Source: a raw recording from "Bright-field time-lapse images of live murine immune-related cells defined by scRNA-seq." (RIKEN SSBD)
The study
The depositors filmed single live mouse cells in bright field, then isolated them with an automated cell picker and assigned each cell's type by single-cell RNA sequencing. One set covers three cell lines (T cell, leukemia, hematopoietic progenitor), apparently imaged as a mixture (inferred from the file name); another covers primary blood mononuclear cells.

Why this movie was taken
It is one of many recordings in a collection pairing live-cell images with sequencing-defined types, and was not chosen for a particular event. The cell of interest was assigned to the hematopoietic progenitor line; any other cell in view is of unknown type. Greyscale transmitted light, Nikon Ti2-E inverted microscope, 20x objective, one focal plane; brightness is optical contrast and depends on focus, not a reporter. 30 frames, 1 min apart, 0 to 29 min. The field is 32 x 32 µm, enlarged 4x to 0.08 µm per pixel, with fixed contrast and no averaging. The crop appears re-centred on the cell in each frame (inferred), so travel cannot be measured and surroundings may shift. No treatment or control is recorded; medium, temperature and substrate are unknown.

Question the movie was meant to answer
What do the cell's shape, outline and internal texture look like, and do they change over 29 min?

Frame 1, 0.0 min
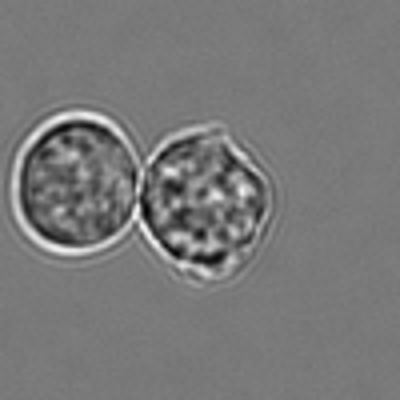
The cell at the centre of the field, presumably the one later sequenced as a hematopoietic progenitor, is about 10 by 12 µm and touches a rounder neighbour of unknown type. Cells of this kind normally live loosely attached or in suspension. In other leukocytes and progenitors, an actomyosin cortex under the membrane holds the cell round, while local actin polymerisation pushes out ruffles and local detachment of membrane from cortex lets blebs swell. Those processes work over seconds to minutes, so one frame per minute can follow changes in outline but will miss fast steps.

The progenitor's cortex is not evenly tensioned now: its margin is drawn into a corner at one end, runs nearly straight beside it, and carries a thin, uneven fringe at the opposite end. That fringe is probably a ruffle or small blebs, and a still frame cannot separate them. Inside, coarse mottling reflects refractive differences among organelles, vesicles and perhaps chromatin; no nucleus can be outlined. The neighbour has a smooth, circular edge and finer texture, as expected of a quiet, evenly tensioned cell, though a different focal height could contribute. The two meet at a narrow contact, which could be adhesion, chance or a recent division. The movie will test whether the progenitor's irregular shape is active remodelling or fixed.

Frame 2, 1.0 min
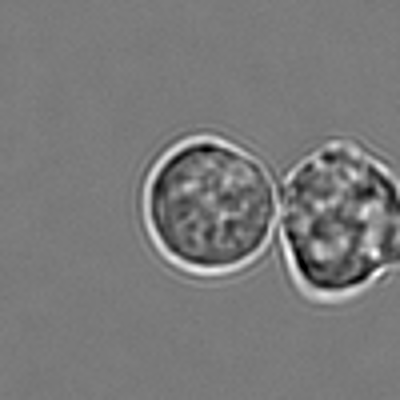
The irregular cell is actively remodelling its surface. Within a minute its ragged end has become a smooth, rounded arc, the opposite corner now carries a small lumpy fringe, and the side away from its neighbour bends inward at a shoulder, with material continuing out of view. Local actin-driven protrusion with cortical contraction probably explains this, though the cell may also have rolled, and the part beyond the shoulder could be a protrusion or a third cell.

The round cell keeps its fine texture and nearly circular outline, but one stretch of its edge facing the irregular cell has flattened slightly, so its cortex may not be entirely quiet. The two still touch at a narrow point, which favours weak adhesion over a passing collision without proving it.

One correction: the round cell is now near the centre, so the tracking seems to have switched cells, and calling the irregular one the sequenced progenitor is no longer secure.

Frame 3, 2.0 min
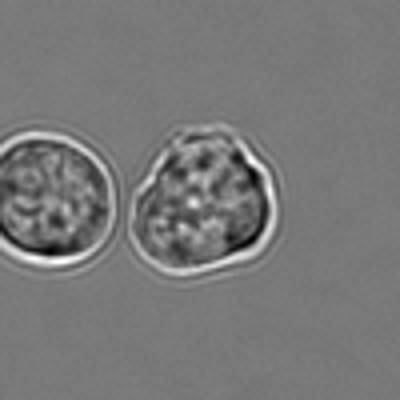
The irregular cell keeps reshaping its cortex and has come away from its round neighbour: a gap of about 1 µm of clear medium now separates them. No tether is visible, so the contact was probably weak or incidental, although cell movement or drift could also have parted them.

The lumpy fringe has given way to a thin, flat-topped cap about 5 µm wide, bounded by a bend in the margin on each side. Its low contrast suggests little organelle content, which fits a bleb or a broad actin-driven ruffle. The indented shoulder has become a blunt, rounded side, and the inner mottling has rearranged, through internal movement, rolling or a focus change.

The medium beyond that side is empty, so the material seen there earlier was more likely this cell's own lobe, since drawn in, than a third cell.

The round cell's visible edge is smoothly curved again, so its flattening was brief. The irregular cell is re-centred, leaving the sequenced cell's identity unresolved.

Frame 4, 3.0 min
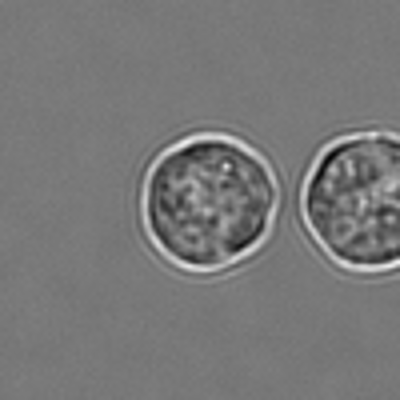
Both cells are remodelling their cortex, and the two now look alike. The centred cell is most likely the earlier round neighbour, now tracked again, because the spacing and order of the pair fit and the medium beyond the irregular cell was empty a minute ago. Identity is inferred, since the interior patterns cannot be matched.

On that reading, the round cell has pushed a blunt, low corner toward its partner, with a slight indentation and a flattened stretch beside it. A small actin-driven bulge or shallow bleb with uneven cortical tension is probable, so this cell too is active.

The irregular cell, partly out of view, has lost its flat-topped cap along the visible margin. Two nearly straight flanks now meet at a blunt corner facing the gap, with a faint break at its top, so its cortex remains unevenly tensioned. Its mottling has become about as fine as its partner's. The cap was probably drawn in within a minute, as blebs and ruffles can be, although rolling could hide it and a focus change could refine the texture.

The gap has widened to about 2 µm, again with no visible tether, which further argues against lasting adhesion.

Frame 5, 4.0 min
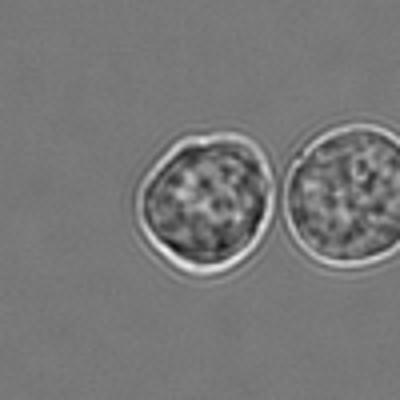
Both cells keep redistributing cortical tension and protrusion within a minute. The centred cell has drawn in the blunt corner it held toward its partner, leaving a mostly smooth curve there, while its opposite flank has straightened into a new corner and a shallow notch has appeared along one side. Local contraction at the notch with bulging beside it is probable, but rolling could also bring these features into profile.

The partner has lost its straight stretches and become nearly circular, apart from a small step in its margin near the gap. The step may mark the edge of a shallow bleb or ruffle, or be the earlier break, displaced by rolling. Its mottling is about as fine as a minute ago, while the centred cell's has coarsened, by reorganisation or a focus change. Shape and texture therefore cannot identify either cell, and my identity assignment rests on order alone.

The gap has narrowed to about 1 µm, so the earlier widening was not steady separation; drift or motility could explain both.

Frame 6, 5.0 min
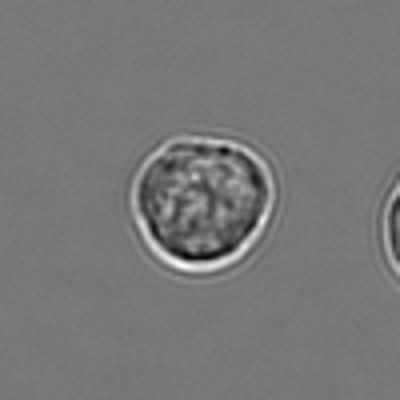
The two cells have moved well apart, and the centred one is still remodelling its cortex. The gap has grown from about 1 to 9 µm in a minute, again with no visible tether, which argues strongly against firm adhesion. Neither cell shows an obvious elongated, crawling shape, so drift or rolling of loosely attached cells probably explains more of this than active migration, although a fast crawl between frames cannot be excluded.

If this is the same centred cell, its notch has filled out and its flank corner has rounded off. A low, flat-topped cap about 5 µm wide now lies on the notched side, with a clear bend at one end and a faint inner line beneath it. Membrane bulging off the cortex or a broad ruffle would fit.

The cap resembles the one on the irregular cell at 2 min, so either both cells make such caps or my identity assignment is wrong. The interior mottling is finer and rearranged, by internal movement, rolling or focus.

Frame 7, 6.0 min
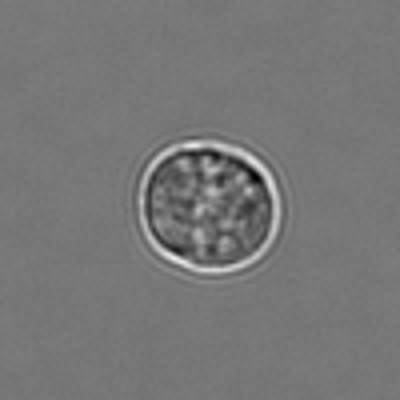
The centred cell has lost its cap and returned to a nearly even, slightly oval outline about 11 µm across, so the cap was probably drawn in within a minute as cortical actomyosin re-formed beneath it. The cortex is still not uniform: on roughly the opposite side the margin bends slightly inward, then swells into a low, smooth bulge with a pale inner border. A new shallow bleb or broad ruffle would fit, but a rolling cell could also have carried the old cap there. The overall width barely changed, giving no sign of general swelling or shrinkage.

The interior mottling has broken into more separate spots, including a rounded one about 1 µm wide near the bulge. It may be a vesicle or granule, though a focus change could produce the same pattern.

The partner has left view. Only slightly more separation than at 5 min is needed for that, and a tracking switch remains possible, so continuity of the centred cell is assumed.

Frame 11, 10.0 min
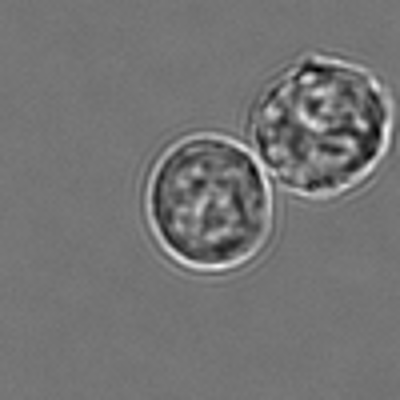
The centred cell keeps remodelling its cortex, with each distortion lasting about a minute. The 6 min bulge was gone by 7 min, when one flank had flattened beside a corner. By 8 min the cell was rounder, by 9 min it had a new shallow indentation on a different flank, and that too has smoothed out. Local actomyosin contraction followed by relaxation probably explains this, though rolling could bring different sides into profile. The interior mottling rearranged in every frame, so the spot noted at 6 min cannot be followed.

A neighbour about 11 µm across now touches the centred cell. It was out of view a minute ago, so it closed at least about 11 µm relative to this cell if tracking held. That is fast for crawling; drift or a tracking switch is more likely. Its coarse texture and pointed margin recall the irregular cell at the start, so the original pair may have re-met, but a different cell is possible. The contact is narrow, with little deformation of either cell, so adhesion remains unproven.

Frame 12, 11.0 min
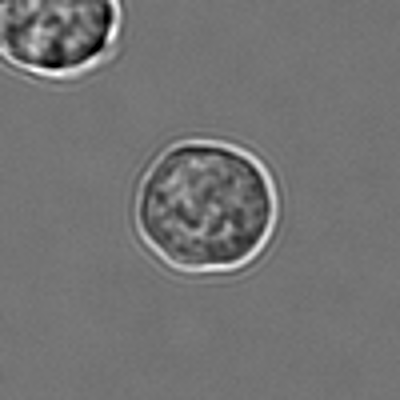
The contact seen a minute ago did not hold. The centred cell now stands alone, its former contact side smoothly rounded with no tether or pulled-out membrane. The only other cell in view is partly cropped, about 9 µm away on a different side. If it is the same neighbour, it shifted roughly 23 µm relative to the centred cell. Assuming a tracking switch still requires a shift of about 22 µm, so drift, flow or a third cell is likelier than crawling. Any adhesion was probably weak or brief.

The centred cell's cortex has become uneven again. Two flanks have straightened, with blunt corners between arcs, and a very shallow inward bend lies along a third stretch. Its long axis has also changed direction, while its width stays near 11 µm. Local actomyosin contraction could redistribute the cell this way without swelling, although rolling remains possible. The mottling is again rearranged but still fine.

The other cell carries a faint, low fringe facing the centred cell, possibly a ruffle or shallow bleb.

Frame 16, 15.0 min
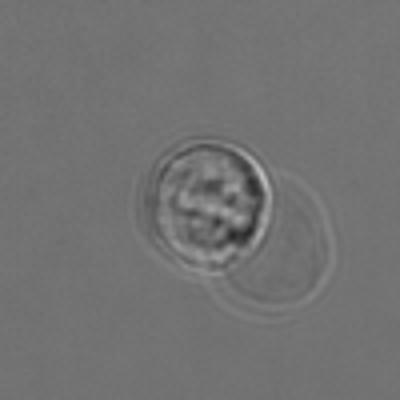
The centred cell keeps shifting its cortical tension until 14 min, and the faint lobe that then appears beside it is unlikely to be part of its living surface. At 12 min its corners are blunt, at 13 min one flank has drawn in nearly straight, narrowing the cell to about 9 µm, and by 14 min that flank has rounded and a new flat stretch and corner lie opposite. No neighbour is in view from 12 to 14 min, so these changes need no contact.

At 15 min a nearly textureless disc about 11 µm wide shows through the granular body, its centre about 5 µm away, and a pale rim lines the other side. The grain of the empty medium softens in the same frame, which no change in a cell could cause. Most likely overlapping exposures of this one cell, at slightly different moments, were blended where two fields of the mosaic meet; lone cells in other recordings of this collection double in the same way. The cell therefore seems to have moved by about half its width between exposures, as a loosely held cell would by drift or rolling.

The weaker edge and narrower body then come from the mixing, and give no evidence of ballooning, leakage or lytic death.

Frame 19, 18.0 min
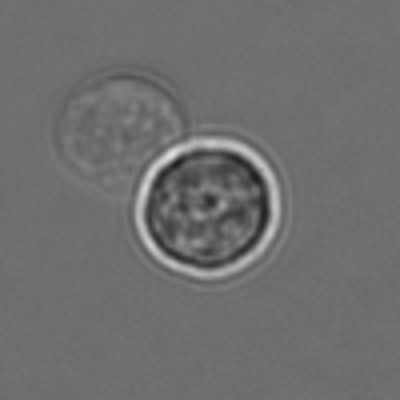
The cell has most likely stayed single and intact while two recorded positions of it fade into each other. By 16 min both outlines are themselves doubled and cross transparently, by 17 min the new copy is a complete round cell with its own mottling, and by 18 min it is nearly at full contrast and about 11 µm across, with an intact margin. The old copy dims in step, and the grain of the empty medium is at its softest at 16 to 17 min and recovering at 18 min. This is what a cell crossing the overlap between separately exposed fields would give. Two real cells lying one above the other would each have appeared in the earlier exposures, yet only one was visible at 14 min.

The separation of the copies, from about 5 to 9 µm, probably reports how far the cell drifted or rolled between exposures, and not two cells sliding apart. It implies weak attachment, although a small misfit between fields could contribute.

The fading copy keeps its outline and fine texture, so there is no sign of damage, budding or division. The smooth, round margin at 18 min can then be read as this cell in a nearly even state, seen at a slightly different focus.

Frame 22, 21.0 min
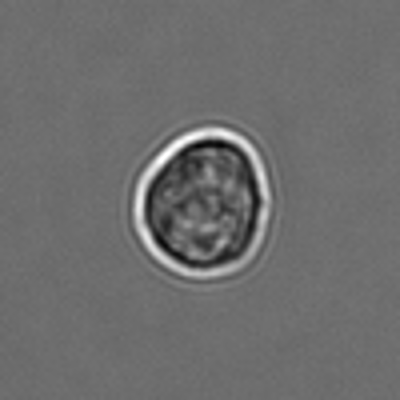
The centred cell has gone back to uneven cortical tension after its nearly round pause. By 19 min one flank had flattened, by 20 min the cell was rounder again, though that flank stayed slightly flat, and at 21 min it is straight once more. The opposite side now bends at a small, sharp corner, and the cell is about 10 by 11.5 µm. Local actomyosin contraction probably redistributes the cell without swelling it, though rolling could also bring these sides into profile. The mottling again rearranges from frame to frame.

The faint disc beside it is almost gone at 19 min and absent from 20 min, just as the grain of the empty medium returns to normal. That fits the last trace of a blended earlier exposure of the same cell better than a neighbour leaving focus or losing its cytoplasm, so no death or departure needs to be invoked. The flattening at 19 and 21 min then happened with no neighbour present. The cell's edge now stands out more strongly than before 15 min, probably because this part of the field was focused differently, so its apparent texture and width cannot be compared closely with the earlier ones.

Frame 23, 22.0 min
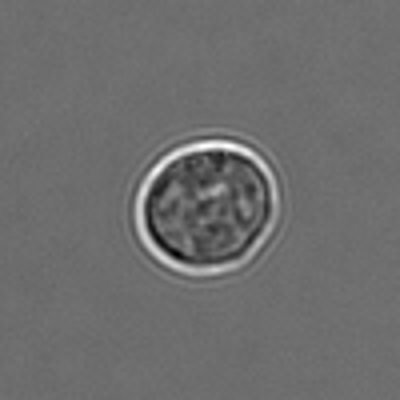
The centred cell has redistributed its cortical tension again, with no neighbour in view, which strengthens the case that these distortions need no contact. The flank that was straight at 21 min has bowed out into an even arc and the small sharp corner has gone. On roughly the side opposite the old flat flank, a straight stretch about 4 µm long now ends in a blunt corner. The long axis has turned by about 50 to 60° and shortened from about 11.5 to 11 µm, with little change in projected area, so the cell shows no clear swelling or shrinkage.

Relaxation of actomyosin on one side and contraction on the other would fit. An in-plane turn of that size could carry the long axis round, but the old flat flank and sharp corner should then have kept their form, and neither did; rolling out of the plane remains possible. The interior mottling has rearranged again, so it cannot decide between them. The margin is intact, with no bleb or ruffle.

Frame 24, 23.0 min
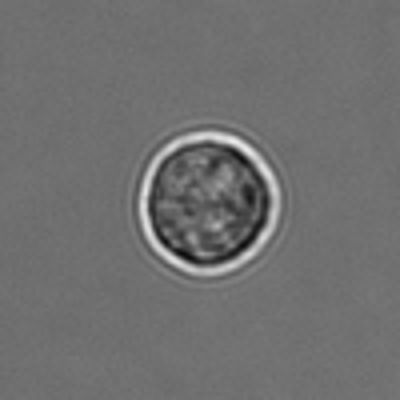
The centred cell has relaxed its strongest distortion and is nearly round again, still with no neighbour in view. The 4 µm straight stretch and its blunt corner have filled out into a gentle curve, so that distortion also lasted about a minute. The cortex is not fully even: the adjoining flank, smoothly arched at 22 min, is now slightly straightened and meets the next arc at a low, blunt bend. Probably actomyosin tension fell where the flat stretch had been and rose modestly beside it, and the cell, now about 11 by 11.5 µm, shows no clear swelling.

Rolling could still bring a rounder profile into view. A dense spot about 1 µm across lies just inside the margin near that bend, and a smaller, fainter one lay close to the same place before. If it is the same granule or organelle, large rolling is less likely, but the rest of the mottling has rearranged and the match is weak. The margin remains intact, without blebs or ruffles.

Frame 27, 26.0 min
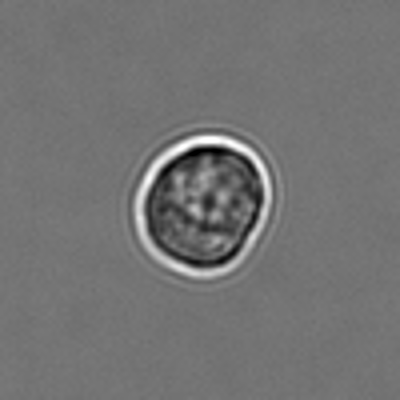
The centred cell is still redistributing cortical tension with no neighbour in view. By 24 min two nearly straight flanks met at a blunt corner, with a slight inward bend on another side; by 25 min those flanks had rounded and a small dent lay elsewhere. Now a different flank bends gently inward while the opposite one has straightened, narrowing the cell to about 10 µm between them and about 11.5 µm across.

Actomyosin contraction on both flanks, or one pulling against the other, is probable. It is not a convincing division furrow, since only one side is indented and the cell has not elongated. The projected area is slightly smaller than at 25 min, but the cell may have become taller or tilted, so this does not show volume loss.

The marginal granule of 23 min cannot be followed reliably, which weakens my argument against rolling. The margin remains intact, without an obvious bleb or ruffle.

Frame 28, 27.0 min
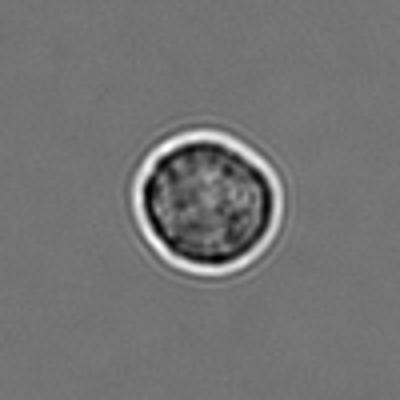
The centred cell has let go of its last indentation and drawn in a different pair of flanks. The inward bend of 26 min has filled out into an even arc, and the straight side opposite it is now rounded. About a quarter-turn around the margin, one flank has become nearly straight, with a trace of inward bend over about 4 µm, and the flank facing it has flattened slightly. Actomyosin tension probably relaxed at the old sites and rose at the new ones. An in-plane turn of about 90° would also carry the bend and its opposite flat side to these places, but the bend is now shallower and the mottling shows no clear matching rotation, so turning alone does not explain the change.

The projected area has risen again, to about 11 by 12 µm, so the smaller profile at 26 min was temporary and more likely a change of height or tilt than lasting volume loss. The margin remains intact without a clear bleb, and relaxation of the one-sided indentation further weakens the case for division.

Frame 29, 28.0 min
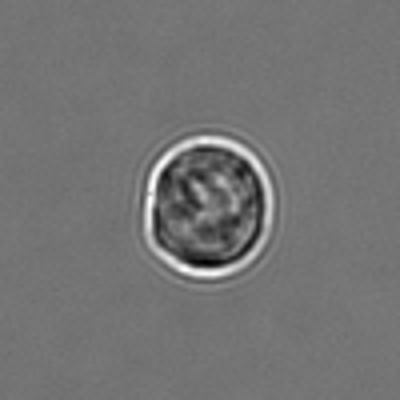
The centred cell has narrowed again by redistributing its cortex, with no neighbour in view. The inward-bent flank of 27 min has filled out into an even arc. On the opposite half, one side has straightened over about 4 µm and meets a shorter flat stretch at a blunt corner. Actomyosin tension probably fell at the first site and rose along the second.

The cell has lost more than 1 µm of width across the new flat side but little in the other direction, leaving it about 10 by 11 µm. This repeats the smaller profile of 26 min, which recovered within a minute, so a change of height or tilt still seems likelier than volume loss, and rolling of a slightly flattened cell would look similar.

The interior has become coarser, with streaks and curved bands up to about 3 µm long. Organelles or nuclear folds could produce them, but so could a shift in focal height, and no nucleus can be outlined. The margin shows no bleb, and with no opposed furrows there is no sign of division.

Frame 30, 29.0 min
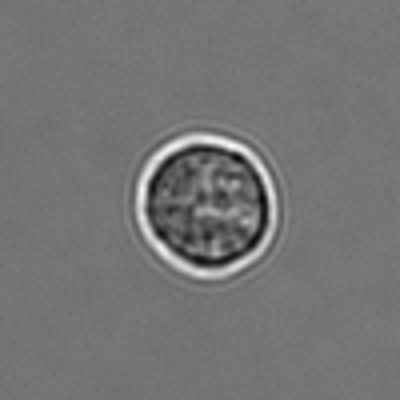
The centred cell has widened again by relaxing one stretch of its cortex while others stay or become taut. The side that was straight at 28 min has bowed out into an arc, but the short flat stretch beside it persists and is now slightly longer. A new, slightly flattened flank meets it at a blunt apex, and a faint inward bend has formed on the far side. Because one flat stretch stayed in place while its neighbour rounded, local changes in actomyosin tension fit a little better than whole-cell rolling, though a rolling cell could still do this.

The cell is now about 10.5 by 11 µm, having regained most of its 27 min width, so the 28 min narrowing was again brief, not lasting volume loss; a focus shift may add to the apparent gain. The coarse streaks have given way to finer mottling.

The recording ends with an intact margin and no clear bleb, furrow or lysis in this cell. Its outline kept changing within minutes. It is the cell the recording follows at the end, which makes it the best candidate for the sequenced progenitor, but tracking ambiguity leaves that link unproven.

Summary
Loosely attached blood-lineage cells like these usually stay round because an actomyosin cortex tenses the membrane, while local actin growth or membrane detachment makes ruffles and blebs. In other blebbing cells a bleb expands in about 10 to 30 s and retracts over 1 to 2 min [PMC4632591], so one frame per minute can miss most of a cycle. Here the cells kept roughly the same size, about 10 to 12 µm, but their outlines changed almost every minute. At 0 min an irregular, coarsely mottled cell touched a smoother, rounder one. They separated by 2 min, and low caps and notches appeared and vanished by 6 min. A neighbour touched the centred cell at 10 min and was apart by 11 min, so adhesion was probably weak.

From 15 to 19 min the cell appears double, as a fading granular copy and a strengthening second one. The grain of the empty medium softened at the same time, and lone cells in other recordings double in the same way, so these are most likely blended exposures of one moving cell at the seam between fields. They are not evidence for a ballooning membrane, a second cell or a dying one. From 20 to 29 min the cell, alone, kept flattening, indenting and rounding, probably through shifting cortical tension, although rolling could contribute. I saw no clear division or death.

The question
The movie answers this partly. The centred cell is round to slightly oval with a mostly smooth margin, interrupted by flat stretches, blunt corners, shallow dents and occasional low caps. These change within about a minute: compare the notch at 4 min, the near-round profile at 23 min and the uneven outline at 29 min. From 20 to 29 min its projected area stayed within about 6% of its mean, with no lasting trend. The interior is mottled without a definable nucleus, and its pattern rearranges in nearly every frame, but movement, rolling and focus cannot be separated. The 20 to 29 min stretch is the clearest, as one isolated cell stays in view; shapes and textures at 15 to 18 min should not be used, and focus differs before and after. Probable tracking switches at 1 to 3 min, and possible ones when the neighbour passed at 10 to 11 min, keep the link to the sequenced progenitor unproven, but the doubling at 15 to 18 min need not be a switch.

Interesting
1. The cell kept deforming with no neighbour visible at 12 to 14 and 20 to 29 min. This could mean spontaneous cortical tension changes that need no contact. I am fairly sure of the outline changes, but only moderately sure of their cause: some successive outlines nearly match after a turn in the plane, though the mottling does not turn with them. Imaging labelled F-actin and myosin in 3D every few seconds, with and without blebbistatin, would separate contraction from rolling.

2. The two copies at 15 to 18 min lie about 5 to 9 µm apart, so the cell probably moved that far between overlapping exposures. This would fit drift or rolling of a weakly attached cell. I am fairly confident of the doubling, less so of the distance, since fields may not be perfectly aligned. The unstitched fields with their exposure times would settle both.

3. Cells touched and parted within minutes, at 0 to 2 and 9 to 11 min, without visible tethers or much deformation. This suggests weak adhesion, but drift and uncertain identity leave me moderately sure at best. Uncropped movies of individually labelled cells, with flow controlled and adhesion molecules blocked, would test whether contacts last longer than chance.

4. Three other cells assigned to the same line form larger lobes or, in one, a persistent knob and tail-like protrusion, so this cell's surface is comparatively quiet. The line may be variable, or cells may pass through quiet and active states; longer recordings of many cells would tell these apart.

